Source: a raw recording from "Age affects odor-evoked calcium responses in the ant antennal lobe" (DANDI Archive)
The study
The authors use volumetric two-photon calcium imaging in living clonal raider ants (Ooceraea biroi) to ask whether odour coding in the antennal lobe differs between young, nurse-like (about two weeks) and older, forager-like (about two months) workers. Ants receive five general odorants, two alarm pheromones or paraffin oil solvent.

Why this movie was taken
It is one of many recordings in that collection, not chosen for what it shows. A 15-day-old worker (clonal line B; ie1-DsRed, ObirOrco-QF2, 15xQUAS-GCaMP6s) is given 3% ethylpyrazine, a general odorant, triggered from 2.4 to 7.4 s. GCaMP6s reports calcium in Orco-positive olfactory sensory axons in the glomeruli. Right antennal lobe; up is lateral, right is anterior (the picture may be rotated or mirrored). Top row: mean of 4 planes 25-70 µm deep; bottom: mean of 4 planes 85-130 µm deep. Left: fluorescence. Right: dF/F against the first 3 volumes (dark grey none, brighter a rise, black a fall). 40 volumes, 1.21 s apart, 0 to 47.18 s; 0.385 µm per pixel. Only 8 of 33 planes are used, so some glomeruli are missed. Planes are aligned in x and y only; depth shifts can cause flicker or mottling, and bleaching slow dimming.

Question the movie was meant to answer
Does calcium in the antennal lobe change around the odour stimulus, and if so where, when and for how long?

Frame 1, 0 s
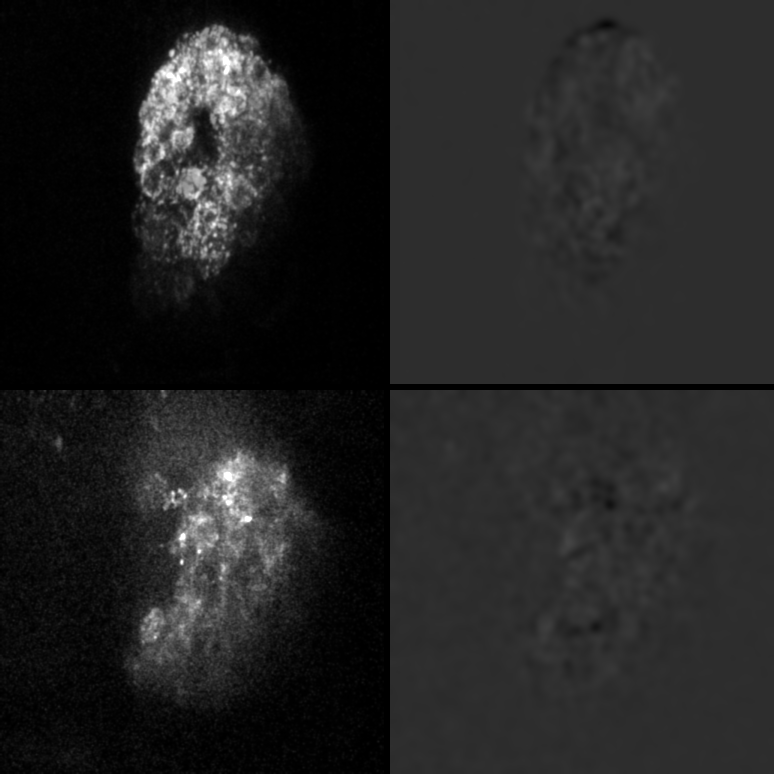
The antennal lobe is resting, about 2.4 s before the odour is triggered. It is the ant's first olfactory relay. Sensory neurons in the antenna send axons here, and in insects generally those expressing the same odorant receptor converge on one glomerulus, where they synapse onto projection neurons and local interneurons. Clonal raider ants have roughly 500 glomeruli. When an odorant opens receptor-Orco channels, the neurons fire, and calcium entering their terminals should brighten GCaMP6s. The signal here is therefore sensory input, not the output of the lobe.

The resting axons already show their anatomy: in the shallower planes their speckled terminals pack into rounded glomeruli, some with brighter rims, around a dark gap that lacks labelled axons, perhaps inner neuropil or a tract. Deeper terminals look dimmer and less distinct, partly because tissue scatters light, so brightness does not rank their activity. The dF/F is nearly flat, with only faint mottling and a dark edge laterally, which fits slight movement better than firing. Because this volume is part of the baseline, flatness means no large departure from rest, not silent axons.

Ethylpyrazine will test which glomeruli its receptors drive, and whether that input is sparse or broad, brief or sustained.

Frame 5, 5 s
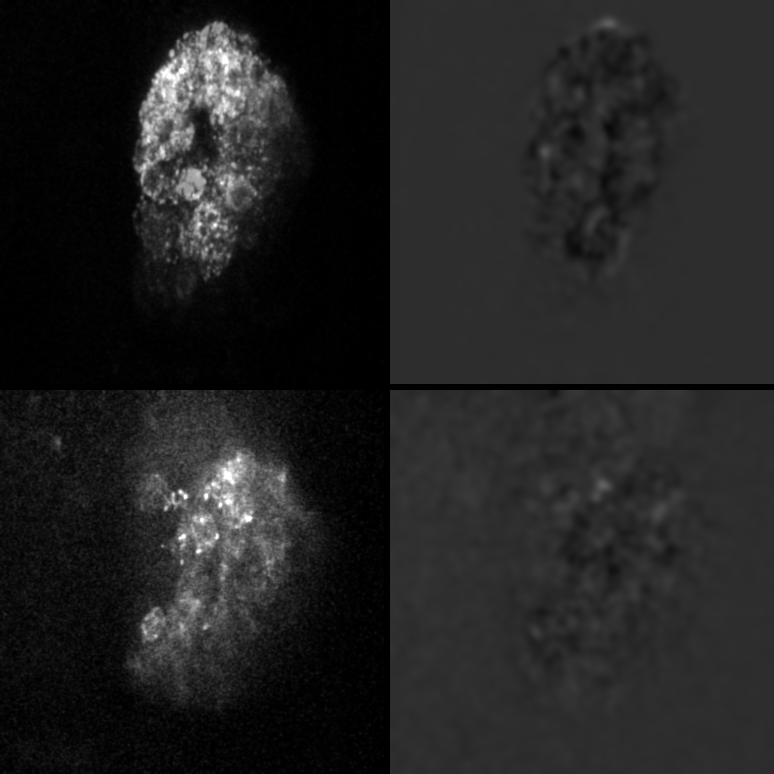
About 2.6 s after the trigger, no glomerulus in these planes has clearly joined an odour response. GCaMP6s normally rises within a second of firing, so strong input should already show unless vapour reaches the antenna late. Ethylpyrazine may instead drive receptors whose glomeruli lie in unsampled planes, or drive them too weakly to stand out.

Most terminals dim slightly instead, in a patchy way that deepens from 4 to 5 s and is strongest in the shallower planes, by about 5% on average. Presynaptic inhibition by local interneurons can lower calcium in sensory terminals, but a small depth shift is likelier: dark and bright patches lie side by side, and a thin crescent along the shallow lobe's lateral margin brightens by almost 20% from 4 s. Axons firing together would fill glomeruli rather than outline the lobe. Bleaching may add a little.

Two small deep patches are the candidates for input. Bright lateral terminals rise by about 25% in the first volume after the trigger and remain up at 5 s, and a fainter patch at the anterior-lateral edge rises with them. Both step up together with the lateral crescent, and neither lasts beyond that first volume in a repeat trial from this ant, so movement of bright terminals could explain them.

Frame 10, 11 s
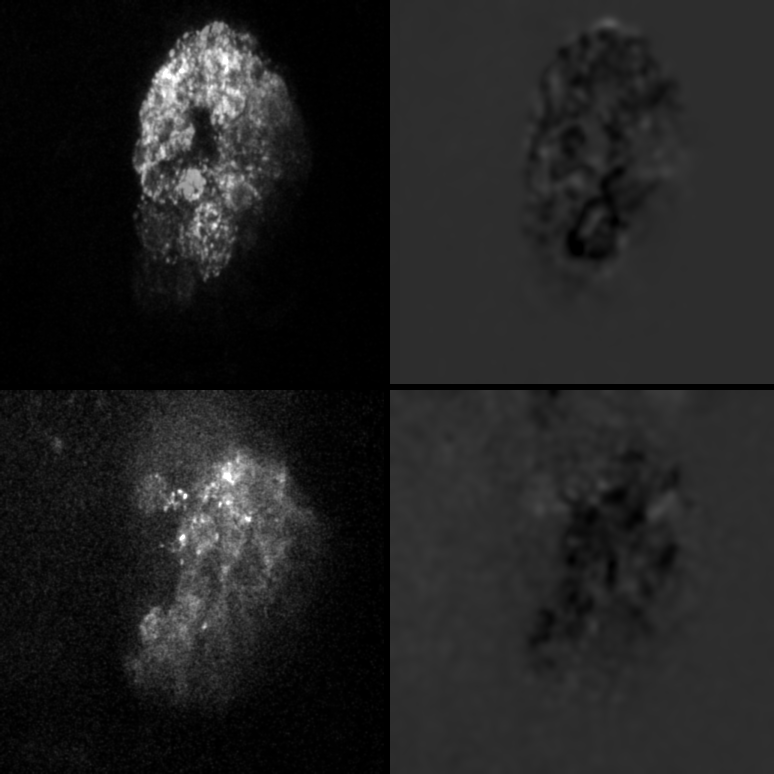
A dim region at the anterior edge of the shallow lobe, about the size of one large glomerulus or two small ones (roughly 15 µm across), now gains signal and is the best candidate for odour-driven calcium entry. It stays at or just below baseline to 7 s, rises by about 7% at 8 s, just after the pulse ends at 7.4 s, and reaches about 18% by 11 s while most of the lobe dims. The lobe hardly shifts between those volumes. In a repeat from the same ant the matching site also rises from 8 s; with solvent alone it does not. Receptors tuned to ethylpyrazine probably feed it. Slow vapour delivery could explain the lag, though a change in focus is not excluded.

Other terminals dim further, the deep lobe steadily from 6 s, and a medial shallow glomerulus mostly along its border. This pattern favours tissue slipping in depth over falling calcium, although presynaptic inhibition cannot be excluded.

The deep lateral candidate shrinks to under 10% after 8 s, roughly as the odour ends, but did not recur as a sustained rise in the repeat, so it remains weak evidence. The deep anterior-lateral patch holds at about 20%; adjoining losses and the same lack of repetition make displacement a live explanation.

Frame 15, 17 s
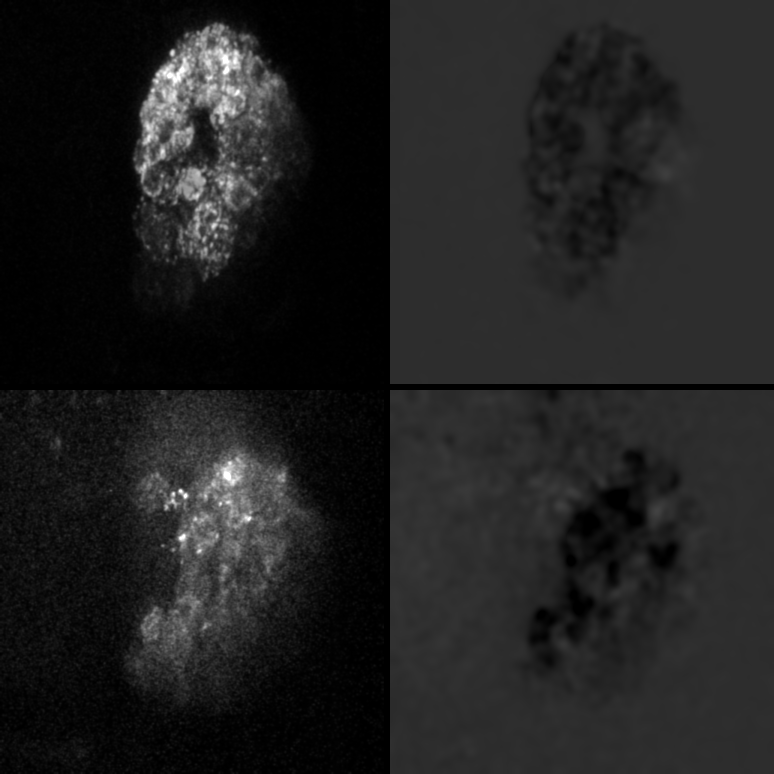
The anterior glomerular region stays 10 to 18% above baseline from 12 to 17 s, almost 10 s after the odour ended, so input to it, if real, is prolonged. It holds through the shift described below, which counts against simple refocusing. In fly olfactory terminals calcium falls quickly once odour stops (PMC3226658), so lingering vapour or slow receptor recovery would be needed. No other glomerulus shows a whole-glomerulus rise, and there is no strong off-response.

Deep terminals keep losing signal volume by volume rather than at one moment: the lateral core passes 20% below baseline by 15 s, an anterior patch falls fastest around 12 s, and the posterior-medial glomerulus pauses, then dims and blurs from about 16 s. The shallow medial glomerulus moves the opposite way, losing most of its dark border between 15 and 16 s, and leaving mild, widespread dimming.

Inhibition recruited by odour should be strongest during or soon after the pulse, so continued deepening argues against it as the main cause. Bleaching could give the gradual part but not the shallow reversal. The lobe has probably shifted or tilted in depth.

The deep anterior-lateral patch lasts throughout, fading by 17 s, but it still borders losses. Posterior-lateral flecks come and go beside bright puncta, so neither is convincing input.

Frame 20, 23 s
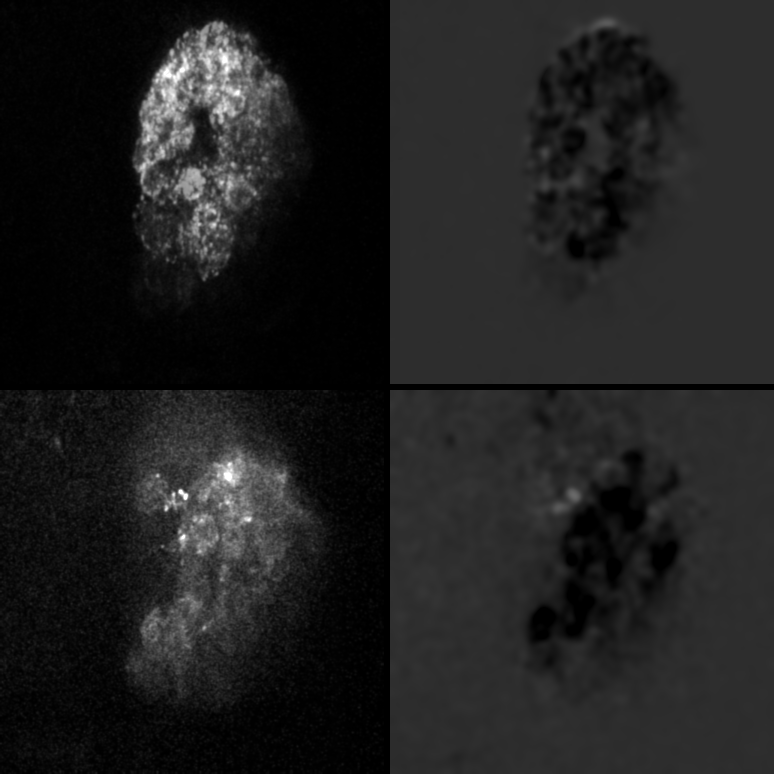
The anterior glomerular region remains 12 to 19% above baseline through 23 s, almost 16 s after the pulse, while its shallow neighbours stay dim. This is still the only extended rise in the sampled sensory axons that fits prolonged odour input; elsewhere tissue displacement remains the better account.

The bright crescent along the shallow lobe's lateral margin, present from 4 s until it faded near 16 s, is missing at 17 to 18 s and returns from 19 s, strengthening by 21 to 23 s while terminals just inside it darken. Because it outlines the lobe instead of filling glomeruli and switches on and off, this edge is probably moving outward or changing depth.

The shallow medial glomerulus's dark border returns at 18 s, eases at 19 s and returns by 21 s. Such reversals fit small tilts better than steady bleaching. The deep losses persist, deepest near 22 s.

The posterior-lateral flecks now change more consistently: they brighten from 18 to 21 s and persist to 23 s, as the bright puncta there sharpen. Late spontaneous activity is possible, but better focus on these puncta is likelier, and the timing argues against direct odour input. The anterior-lateral patch has nearly faded.

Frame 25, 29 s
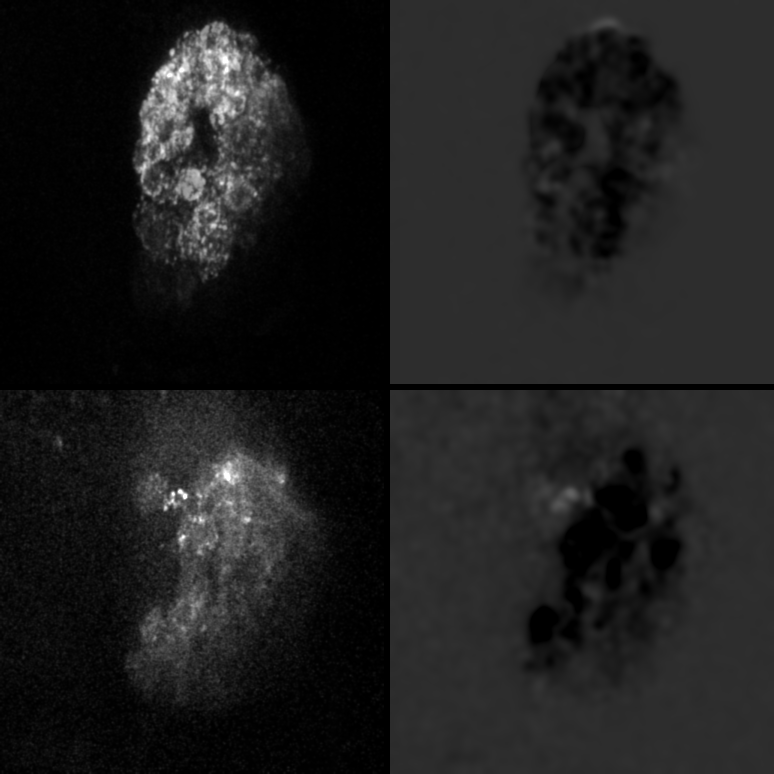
The anterior glomerular region weakens to about 7 to 10% above baseline from 24 to 29 s, so the probable odour-linked input is waning roughly 20 s after the pulse. A slow decline suits clearing vapour or recovering receptors, but dimming shared with the rest of the lobe would also lower it. Other sensory axons show no clear odour-like rise.

The wider pattern still looks mechanical. The lateral crescent fades by 25 s and returns faintly by 28 to 29 s, so that edge probably moves back and forth. The shallow medial glomerulus keeps its dark border until 28 s, then loses most of it within one volume, another step too abrupt for bleaching. Deep losses deepen slowly and merge in the lateral core by 29 s, and the deep posterior-medial glomerulus stays blurred.

A small deep mid-lobe patch brightens at 27 s and fades by 29 s. That time course could suit a spontaneous GCaMP6s transient, but it lies among losses and fills no clear glomerulus. The posterior-lateral flecks persist, varying with the bright puncta beneath them, so they remain poor evidence of firing.

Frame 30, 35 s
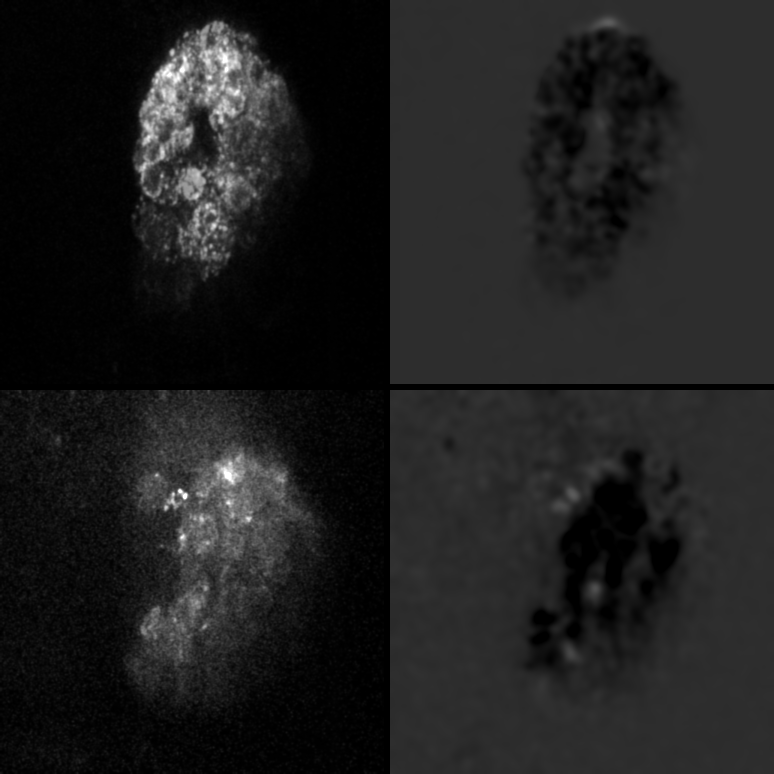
The anterior glomerular region now hovers between baseline and about 7%, apart from one brighter volume at 31 s, so its probable odour-linked rise has nearly ended by 35 s, almost 28 s after the pulse. No other sampled axons show an odour-like rise, and small tissue movements best explain the rest.

Around the shallow medial glomerulus and just anterior to it, losses deepen at 33 s, then give way within one volume to finer, more even dimming. The lateral crescent vanishes by 31 s and returns by 35 s, another reversal that bleaching cannot produce.

In the deep lobe, the lateral losses persist and merge further, whereas the posterior-medial loss breaks up from 33 s as that glomerulus's ring sharpens again. This supports refocusing over recovery from inhibition. The mid-lobe patch returns by 33 s and lasts to 35 s, with a second patch beside the posterior-medial glomerulus from 31 s. Spontaneous firing could cause either, but neither fills a clear glomerulus and both appear around the time that structure refocuses. The posterior-lateral flecks fade by 34 s and partly return at 35 s, weakening the case for sustained firing there.

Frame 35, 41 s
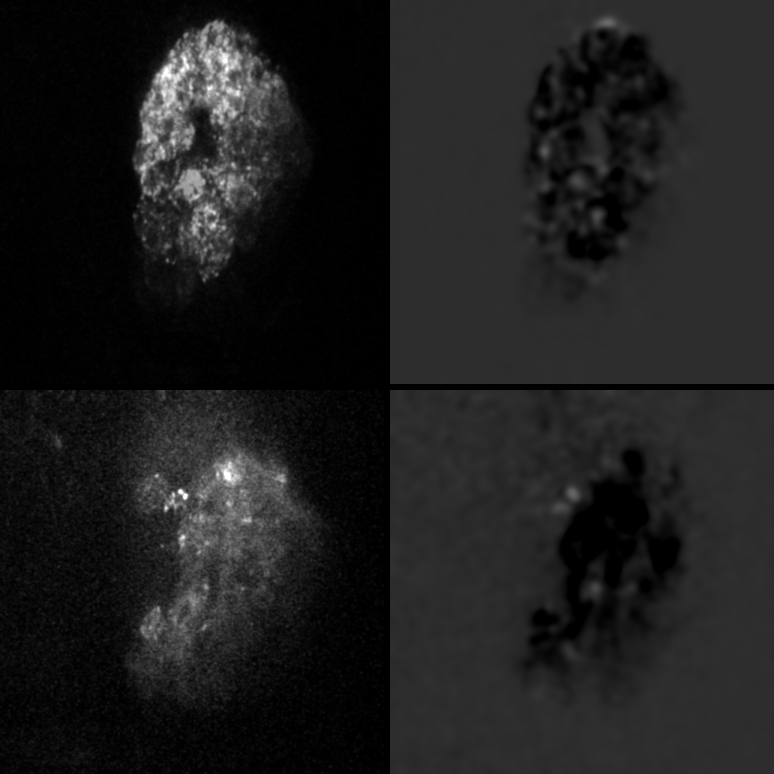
The anterior glomerular region stays within a few percent of baseline from 37 to 41 s, so the probable odour-linked input is over almost 34 s after the pulse. The other sampled sensory terminals keep shifting in ways that fit movement better than firing.

Around the shallow medial glomerulus, the fine, even dimming at 35 s breaks into coarse losses within one volume, deepest along its medial border, and these largely persist to 41 s. Its centre stays closer to baseline than its border. The brightly filled glomerulus just lateral to it hardly changes at all, so bleaching alone cannot set the pattern. The lateral crescent persists.

The deep losses hold nearly steady. The mid-lobe patch lasts throughout, now about 8 s since its return, which is long for a single spontaneous GCaMP6s transient. Sustained firing remains possible, but a lasting change in focus is likelier. The posterior-lateral flecks weaken at 40 s and rebound at 41 s, again over the bright puncta most sensitive to small displacements.

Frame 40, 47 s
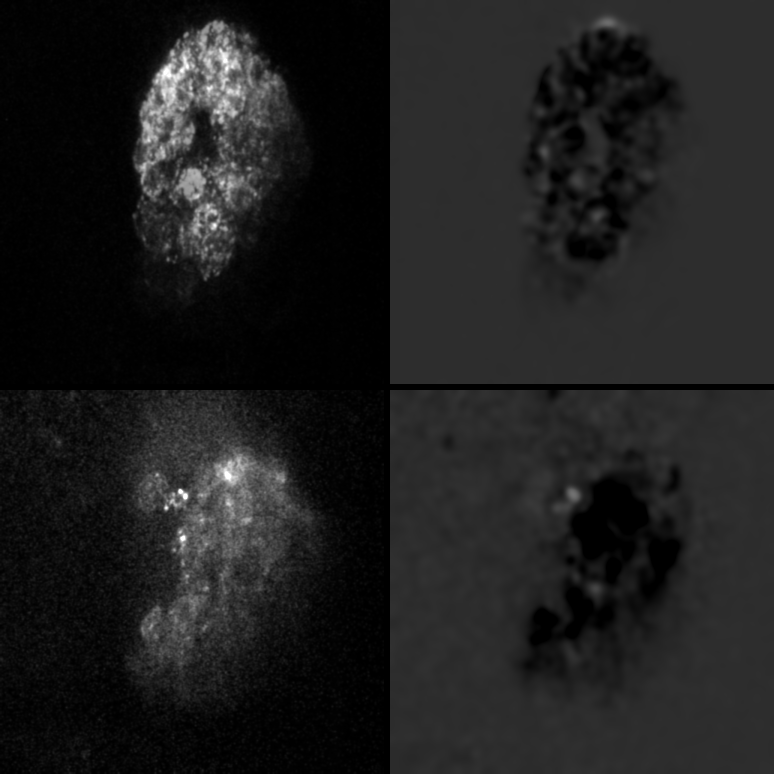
The recording ends, almost 40 s after the pulse, with the anterior glomerular region back at baseline apart from one brighter volume at 42 s. Its rise, from 8 s to about 30 s, remains the one probable odour response in the sampled sensory axons.

Elsewhere, shallow losses soften at 42 and 45 s and coarsen at 44 and from 46 s, while the deep posterior-lateral flecks brighten as those losses coarsen. Opposite changes shared across depths point to the whole lobe moving. The rounded glomerulus beside those flecks gains a faint ring at 44 s, loses it by 45 s and brightens weakly at 46 s. Brief spontaneous firing is possible, but GCaMP6s usually decays more slowly, and the ring follows the same rhythm. The deep lateral tip recovers by 44 s and the core's posterior edge breaks up as a bright punctum there sharpens, so some losses reverse. The mid-lobe patch persists.

Ethylpyrazine therefore probably drives sparse input to one or two sampled anterior glomeruli. Any others it drives lie outside these planes or respond too weakly to detect through movement.

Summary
In the antennal lobe, olfactory sensory axons deliver odour input to glomeruli, where they contact projection neurons and local interneurons. GCaMP6s reports calcium in the axon terminals, so this movie shows input to the lobe, not its output. At rest (0 s), labelled terminals already outline many glomeruli around a label-poor gap. During the odour trigger (2.4-7.4 s), no sampled glomerulus shows a convincing rise; two small deep patches and a lateral crescent step up together at 4 s. From 8 s a dim region at the anterior edge of the shallow lobe, about 15 µm across, rises by 10-20%, holds to about 23 s and returns to baseline by about 37 s, while its surroundings dim. It is the probable odour response. Elsewhere terminals dim patchily from 4-5 s. Deep bright tissue loses about 20% on average, gradually, with most of the loss by about 30 s, and the lateral core and anterior deep lobe lose more. Shallow glomerular borders darken and recover repeatedly, the lateral crescent comes and goes, and deep flecks brighten over bright puncta. Reversals within one volume suggest tissue moving in depth, with some bleaching. Inhibition or a real fall in resting calcium could contribute, but neither can be isolated here.

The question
Probably yes, in one small place. Calcium appears to rise in one or two dim anterior glomeruli of the shallower planes, starting about 8 s (6 s after the trigger, just after the pulse ends), peaking near 11-22 s and ending between about 30 and 37 s. The rise is modest and faint in the change panels because this tissue is dim. Three things favour a response: the matching site rises at the same time in a repeat trial from this ant, it does not rise with solvent alone, and the rise begins without a clear image shift and holds when the lobe later shifts. A second ant given ethylpyrazine shows a stronger anterior rise from about 5 s, although whether it is the same glomerulus is unknown. A shared drift in focus cannot be fully excluded. The two deep patches of 4-5 s are weaker candidates, because neither is sustained in the repeat. Strong, widespread input to these planes is unlikely, and responses confined to unsampled glomeruli would be missed.

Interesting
1. The anterior rise is late and long. In fly terminals calcium falls quickly once odour stops (PMC3226658). Slow vapour delivery, lingering odour or slow receptor recovery could each explain it; the timing is clear, its cause uncertain. Measuring vapour at the antenna and varying pulse length would separate these.

2. One shallow glomerulus near the label-poor gap is filled brightly and holds its signal within about 10% throughout, whereas some neighbours have bright rims and dim centres. Axons may fill glomeruli differently, or resting calcium or reporter level may differ. Full-depth stacks with a calcium-independent axon label and a presynaptic marker would test this.

3. Intensely bright deep puncta persist beside a posterior-lateral glomerulus. They could be large axonal swellings, reporter aggregates or autofluorescent material. Imaging unlabelled ants, then high-resolution imaging or electron microscopy, would separate these.

4. The deep lateral core loses about a third of its signal, more lastingly than most shallow glomeruli. The repeat ethylpyrazine trial loses even more and the solvent trial much less, but the trials also drift differently. Displacement is likeliest; falling resting calcium, perhaps through presynaptic inhibition, is a low-confidence alternative. Full-volume depth registration, a calcium-independent reference, more solvent trials and GABA-receptor blockers would distinguish them.

